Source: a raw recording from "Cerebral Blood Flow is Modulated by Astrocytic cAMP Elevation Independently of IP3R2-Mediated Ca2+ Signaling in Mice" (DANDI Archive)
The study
The authors ask whether a rise in cAMP in astrocytes, the cells that wrap brain vessels, changes vessel diameter, and whether that needs calcium release through the IP3 receptor type 2. In test mice, astrocytes express bPAC, a bacterial enzyme that makes cAMP under blue light.

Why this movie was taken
It is one of many recordings, from the control group compared with bPAC mice. Male C57BL/6j mouse, about 10 weeks, ketamine-xylazine anaesthesia; somatosensory cortex from above, one-photon macroscope, 5 raw frames per s. Albumin-mScarlet labels blood plasma, so surface vessels are bright. Left: fluorescence. Right: smoothed change from the first 18 s (grey none, white brighter, black dimmer; -5% to +5%). Bright lines along both walls mean widening, dark lines narrowing; one bright and one dark wall means movement. Slow, even brightening of all vessels can come from background bleaching. A 25 ms blue-light pulse is expected at about 19 s, but is not stored or clearly visible in this file. Clip 0 to 119.2 s, an excerpt (raw frames 231-830 of 1600), four averaged per frame; sideways shifts corrected, broad brightness changes divided out. Scale not recorded; the picture may be rotated or mirrored.

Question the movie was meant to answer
In a control mouse, do the surface vessels change in width or brightness around and after the light pulse, and if so where and when?

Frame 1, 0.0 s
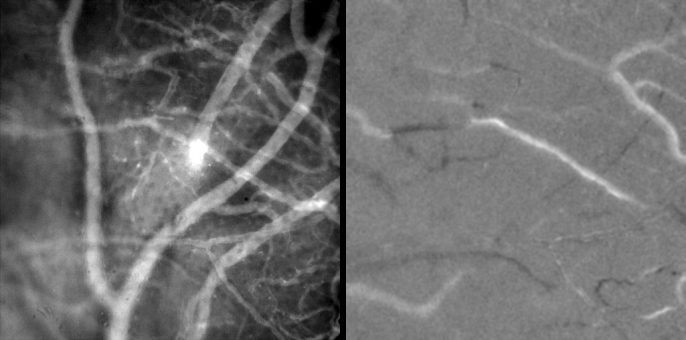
This is the surface circulation of mouse somatosensory cortex, its plasma filled with albumin-mScarlet. The wide, smoothly merging trunks are probably draining veins. The narrower vessels crossing them could be pial arterioles or smaller venules, which one frame cannot sort. The intense spot where one trunk ends may be a vessel turning into the cortex.

Arteriolar smooth muscle sets local blood supply: calcium drives contraction, while cAMP generally favours relaxation. Astrocyte endfeet wrap vessels within the tissue and can influence that tone. The study asks whether astrocytic cAMP changes diameter. Without bPAC, blue light should not make cAMP here, so this animal shows the vessels' own behaviour plus any effect of light alone.

Even before the pulse, the system is not at rest. One long, thin vessel passing beside the bright spot and crossing a large trunk is brighter than its 18 s average along much of its length, as is a curved, branching vessel near the field's edge. The extra signal fills each lumen without separate wall lines, so these segments probably hold more labelled plasma and fewer red cells just now, though slight widening is not excluded. Other thin segments are dimmer, so this is not a uniform bleaching effect, while the large trunks sit near baseline. Later frames must show whether the signal moves with the blood or stays with the wall.

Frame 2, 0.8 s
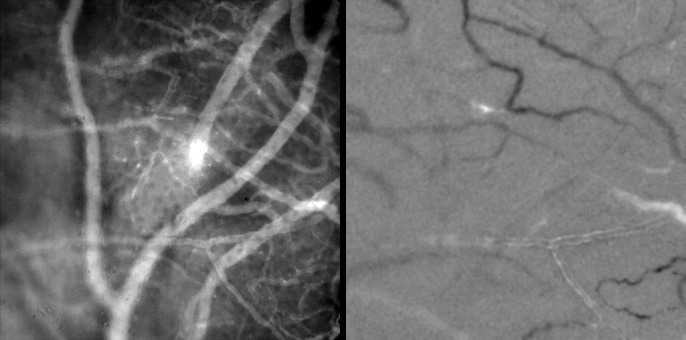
The blood inside these vessels is changing faster than their walls are likely to. Within 0.8 s, the long vessel crossing the trunk loses its brightness along that stretch, while its continuation beyond the crossing becomes bright. The curved, branching vessel swings from bright to dark, and a zigzag vessel darkens along its length. Smooth muscle usually changes calibre over seconds, and these signals fill the lumen, so vasomotion is an unlikely cause.

More probably, stretches of blood with more or fewer red cells are flowing through. Red cells exclude labelled albumin and absorb light, so plasma-rich blood looks brighter. One such stretch may have moved downstream, though this sampling cannot follow its passage.

A thin vessel below, probably an arteriole, and its branch behave differently: paired bright lines along their walls, barely visible before, suggest slight widening. This occurs before the expected light pulse, so it is spontaneous.

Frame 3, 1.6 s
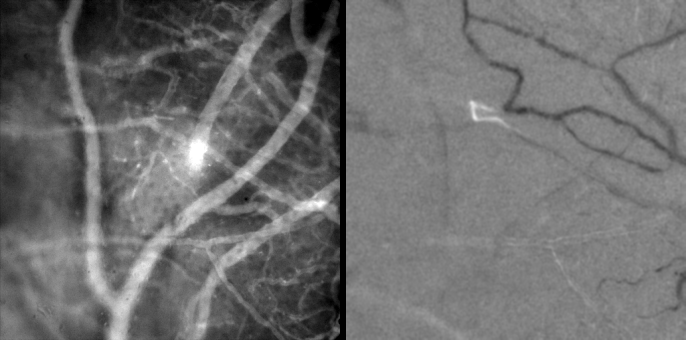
Blood of changing composition is being carried through the small vessels, and this frame supports that reading over vasomotion. At 0.8 s the dark signal in the zigzag vessel faded partway along; now it continues farther and fills a second branch beyond the fork, so blood probably flows from the zigzag into both. The dimming fills each lumen without separate wall lines, as expected if red-cell-rich blood is displacing labelled plasma.

The long vessel fits too. The bright stretch beyond the trunk crossing is gone, leaving the vessel slightly dim, while a new one fills a tiny triangular loop near its beginning and just enters it. Probably plasma-rich blood arrives here in successive boluses, though 0.8 s sampling cannot prove that order.

The lower arteriole's paired wall lines have weakened, so its slight widening is subsiding toward the average. So brief a change could be spontaneous tone or a small focus shift, but it precedes the expected pulse.

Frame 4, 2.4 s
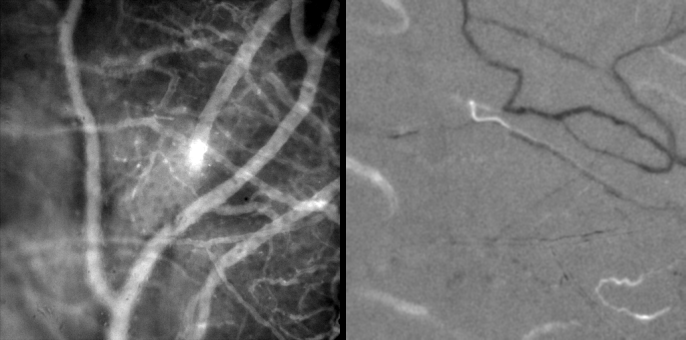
Blood composition is still shifting in the small vessels, each on its own schedule. A small tortuous vessel beyond the lower arteriole's branch has swung from dark to bright, filling its lumen without wall lines. This fits plasma-rich blood replacing red-cell-rich blood better than smooth muscle relaxing. The curved, branching vessel is still dark along its main channel, but its small side tributaries have begun to brighten, so plasma-rich blood may be about to enter it. The dark signal in the zigzag vessel persists and now extends around the end of its second branch, where the two branches seem to rejoin. In the long vessel, however, the bright stretch still sits near the triangular loop and has not clearly advanced, so my idea of boluses passing along it gains no support here.

The lower arteriole's paired lines have gone from faintly bright to faintly dark, so it is now probably slightly narrower than average. Spontaneous tone, a pressure pulse or a focus shift could explain this.

Broad, blurred arcs also brighten near the edges; these are probably out-of-focus vessels, perhaps dural, and not pial dilation.

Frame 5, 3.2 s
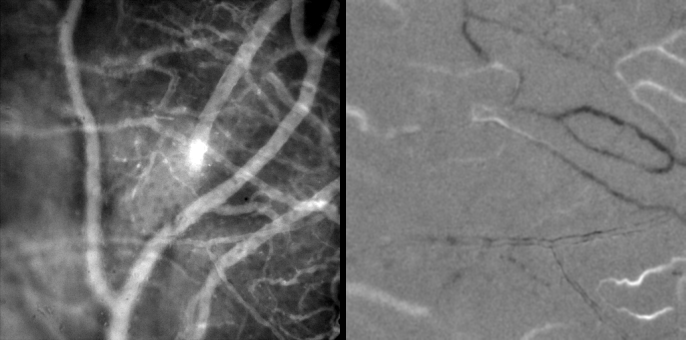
Separate streams of blood seem to be meeting in the zigzag vessel. A side branch has filled with plasma-rich blood, and from its junction the zigzag carries a bright stream beside a dark one in the same lumen. Blood from two sources often runs side by side where venules join, so this vessel is probably a venule. The loop stays dark, as expected if it lies downstream and has yet to receive the brighter blood. The curved, branching vessel brightens from its tributaries inward, which is also a venous pattern. The long vessel has darkened farther along, toward its far end, which fits transport, while brightness near its triangular loop weakens.

The lower arteriole is different: the dark lines along both walls strengthen and extend into its branch. Paired lines argue against sideways movement and suggest slight narrowing, about 2.4 s after it looked slightly wide. Its smooth muscle may be tightening, or its wall may be following a pressure wave. Still before the expected pulse, this is spontaneous.

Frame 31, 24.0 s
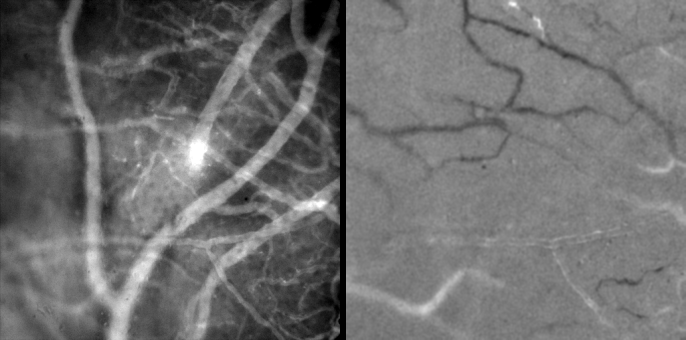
The lower arteriole has its own rhythm, and it pauses around the time of the expected pulse. Before that, its paired wall lines turn bright and dark about every 3 to 4 s. From about 17.6 to 21.6 s they stay near baseline, the calmest stretch so far, then swing from dark at 22.4 s to bright at 24.0 s, through the same range as before. The calm begins before 19 s and nothing widens or narrows during it, so an effect of light is doubtful; a rhythm of pressure or tone can falter by chance.

Plasma-rich blood is also passing through the zigzag venule and its loop in one resolved pass. A bright stretch fills the zigzag, spreads past the fork into both branches of the loop as the upstream end fades, then leaves the whole zigzag dark, with only the loop's far end still bright. This confirms the flow direction inferred earlier and strengthens the case that shifting red-cell content, not vessel width, drives these lumen-filling signals.

About 5 s after the expected pulse, no vessel shows sustained widening or narrowing, and the large trunks stay near baseline. This fits a control without bPAC, though a slower response could still appear.

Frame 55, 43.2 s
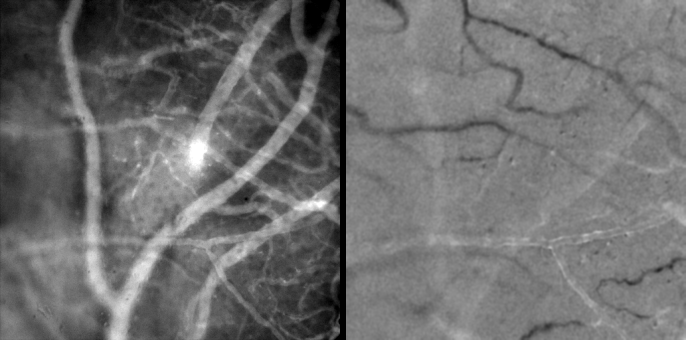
About 24 s after the expected pulse, this control circulation is in much the same state as before: shifting blood composition, with no sustained change in width. The long vessel now supports the bolus idea I had set aside. Plasma-rich blood fills its triangular loop while the vessel ahead is dark, then occupies that stretch as far as the trunk crossing within about 0.8 s, before darker blood follows from upstream. This probably reflects uneven sharing of red cells where small vessels branch.

The lower arteriole is cycling again at its earlier pace: its wall lines go from bright to dark and back in about 3.2 s, with no clear lasting shift. A steady cycle of a few seconds suggests a slow rhythm of tone or pressure, although heartbeat or breathing, sampled too slowly, could mimic one.

The large trunks are now faintly brighter than at 24 s, without paired wall lines. One stretch carries a bright line along a single wall, which points to slight displacement. Slow background bleaching explains the even brightening better than dilation. Any effect of light alone is therefore too small to detect here.

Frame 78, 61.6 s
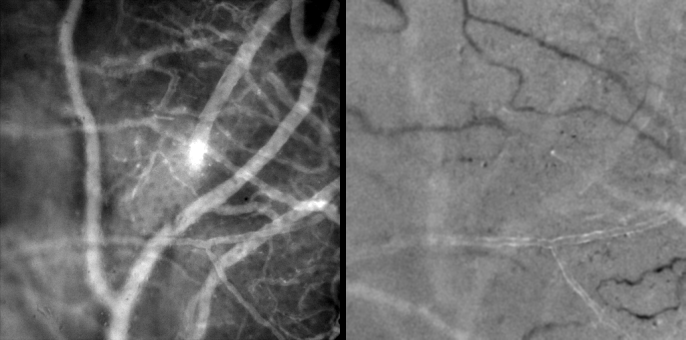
The small vessels now look driven by a shared rhythm. From near baseline, several widely separated ones fill with plasma-rich blood within about 1.6 s, then turn dark. The bright stretch still travels: it occupies the long vessel's feeder, then the long vessel itself, before darker blood follows. Similarly, a sharply bent vessel beside the bright-spot trunk clears, and its dark blood continues across that trunk. Such common timing weakens my explanation of uneven red-cell sharing at individual branches; a slow fluctuation of pressure or tone farther upstream is more likely. Breathing (about 3 per second) and heartbeat (about 4 per second) under this anaesthesia are much faster [PMC8222234] and could appear here only through undersampling.

The lower arteriole's walls are dark while many small vessels are bright, then bright when they darken. Wider arterioles may be sending red-cell-rich blood through the bed, or both may follow the same pressure cycle. Its range shows no clear lasting shift.

The large trunks remain slightly brighter without paired wall lines, as bleaching would predict. One stretch has a dark and a bright wall, suggesting slight displacement. About 42 s after the expected pulse, this control still shows no sustained dilation or constriction.

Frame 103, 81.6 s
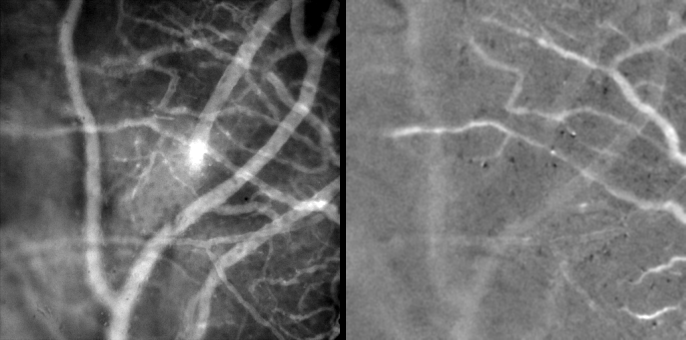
The long vessel is carrying plasma-rich blood in successive boluses, and here the passage is clear. Bright blood fills its upstream part while older dark blood leaves the far end, then occupies the middle and far stretches within about 0.8 s, and a second bolus follows from the feeder about 2.4 s after the first. Flow runs toward the wider end, near a large trunk, so this is probably a venule.

A hooked vessel beyond the bright-spot trunk also behaves like a venous confluence: a narrow bright stream fills it first, then a tributary joins at the bend and the bright blood occupies more of the lumen.

These pulses are staggered, but travel time can account for that. Blood needs about 1.5 s, nearly half a cycle, to go from the long venule's feeder to its far end, so the two ends can look opposite while sharing one rhythm.

The lower arteriole keeps cycling through most of this interval, then stays near baseline from about 78 to 81 s before its walls brighten again. It can therefore falter with no stimulus. The large trunks remain slightly bright without paired wall lines. About 63 s after the expected pulse, no sustained change in width is visible.

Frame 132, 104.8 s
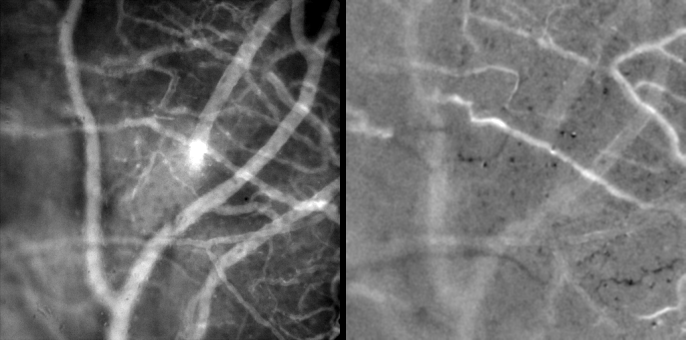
Two feeders are supplying the long venule, and their separate blood columns now explain its boluses better. Plasma-rich blood leaves by the far end, with darker blood behind it. Both feeders then turn bright above the still-dark venule, and within 0.8 s bright blood fills most of its length. By then the straighter feeder has largely lost its brightness while the kinked one stays bright, so the two are probably out of step. Bright fillings come about 3.2 s apart, close to the arteriole's own cycle of 3 to 4 s, so both may follow one upstream rhythm. Since about 93 s, plasma-rich blood has also dominated the venule's far end, with hardly any dark blood between boluses. Its drainage territory may be sending fewer red cells for now.

The curved, branching vessel is probably also a venule: its small tributaries brighten first, then the shared channel.

The lower arteriole's walls go from bright to dark and most of the way back in 2.4 s, with no clear lasting shift. The large trunks are slightly brighter still than at 81.6 s, without paired wall lines, consistent with continued background bleaching. About 86 s after the expected pulse, no delayed dilation or constriction has appeared.

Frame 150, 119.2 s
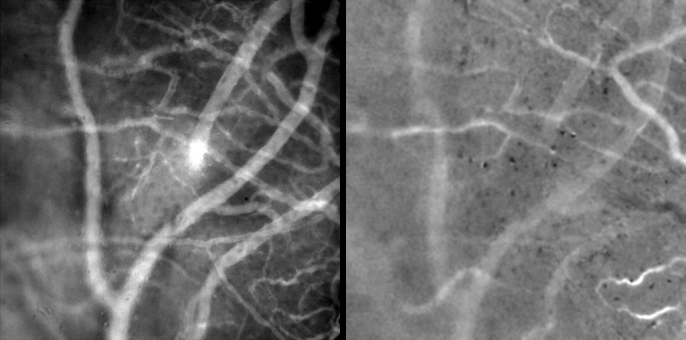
The two feeders of the long venule are again out of step. At 115.2 s the kinked feeder is bright and the venule with it, while the straighter one is dark; that dark blood then takes over the venule, reaching its far end by 116 s and ending the long bright-dominated spell there. Over the last 1.6 s the straighter feeder fills with plasma-rich blood while the kinked one stays near baseline. By now only a thin bright line continues into the venule beyond its upstream part, and the far end still holds dark blood. That suggests the two columns flow side by side with little mixing, so the full-width filling at 104.8 s probably needed the kinked feeder.

The hooked venule repeats its confluence: the arm beyond the bend supplies a narrow bright stream, then a tributary brightens and the bright blood broadens downstream. Changing composition can therefore widen the signal without widening the vessel.

The lower arteriole goes from bright to dark to near baseline within 3.2 s, and the trunks stay bright without paired wall lines. By about 100 s after the expected pulse, this control has shown transient blood-borne brightness changes, but no visible sustained dilation or constriction; smaller changes could go undetected.

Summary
Surface venules collect blood from tributaries, and here its composition keeps changing. The labelled albumin is in plasma, which red cells displace, so plasma-rich blood probably looks bright and red-cell-rich blood dark. From 0.8 s these signals filled, moved along and left vessels without separate wall lines, which fits transport and not vasomotion. Dark blood filled the zigzag venule at 2.4 s, and a bright stretch passed through it around 22 to 24 s. The long venule received successive boluses at 81.6 s, taking about 1.5 s from feeder to far end, supplied by two feeders that were out of step at 104.8 and 115.2 s.

A lower vessel, probably an arteriole, behaved differently. Both its walls brightened and darkened together every 3 to 4 s from start to finish, its apparent width differing by roughly 5 to 15% between phases. Its rhythm matches that of the small venules, several of whose feeders are plasma-rich when it is narrow. Large trunks brightened slowly by up to about 1% without paired wall lines, as background bleaching would predict.

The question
Largely answered for this recording. Brightness changes throughout, mostly in the small venules, but this begins before the expected pulse (0.0 and 2.4 s) and continues to 119.2 s. Only the lower arteriole and its branch show clear, repeated paired wall lines. Its swings precede the pulse, reverse within seconds and keep the same size; its mean width stays within about 3% of its first 18 s, and that of the trunks within about 1%. The one feature near the pulse is a calm spell in the arteriole's rhythm, about 17.6 to 21.6 s, the quietest in the clip. It starts before 19 s, and a shorter calm recurs near 80 s, so light cannot be held responsible. The result fits a control without bPAC, in which light alone has no large effect. Delivery of the pulse cannot be confirmed, and one control cannot test cAMP or the IP3 receptor.

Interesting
1. Venous streams seem to stay separate after joining: a bright stream ran beside a dark one in the zigzag at 3.2 s, and a narrow bright stream continued into the long venule at 119.2 s. This could reflect tributaries with different red-cell content. Fairly sure; label red cells separately and image at high speed.

2. The arteriole and venules share a rhythm of about 0.2 to 0.35 Hz. It could be vasomotion or a pressure wave. Cerebral vasomotion is usually put near 0.1 Hz [PMC12096159], though ear arterioles of awake mice reach 0.25 Hz [PMC4188025]. Undersampled heartbeat is possible, but orderly transit along the venules and a similar rhythm in two other mice, one control and one with bPAC, make a real slow rhythm likelier. A focus shift is unlikely, since trunk edges away from the arteriole do not sharpen in step. Record faster with blood pressure, breathing and ECG, then block smooth-muscle contraction.

3. Bright blood predominates at the long venule's far end from about 93 to 115 s, apart from a dark passage at 108 s, before dark blood returns at 116 s. The trunks also brighten unequally, the left one most. Fewer red cells in some drainage territories could contribute, but trunks brighten in other controls too, so bleaching and uneven background remain likely. Low confidence; count red cells, measure flow and compare recordings without the blue pulse.

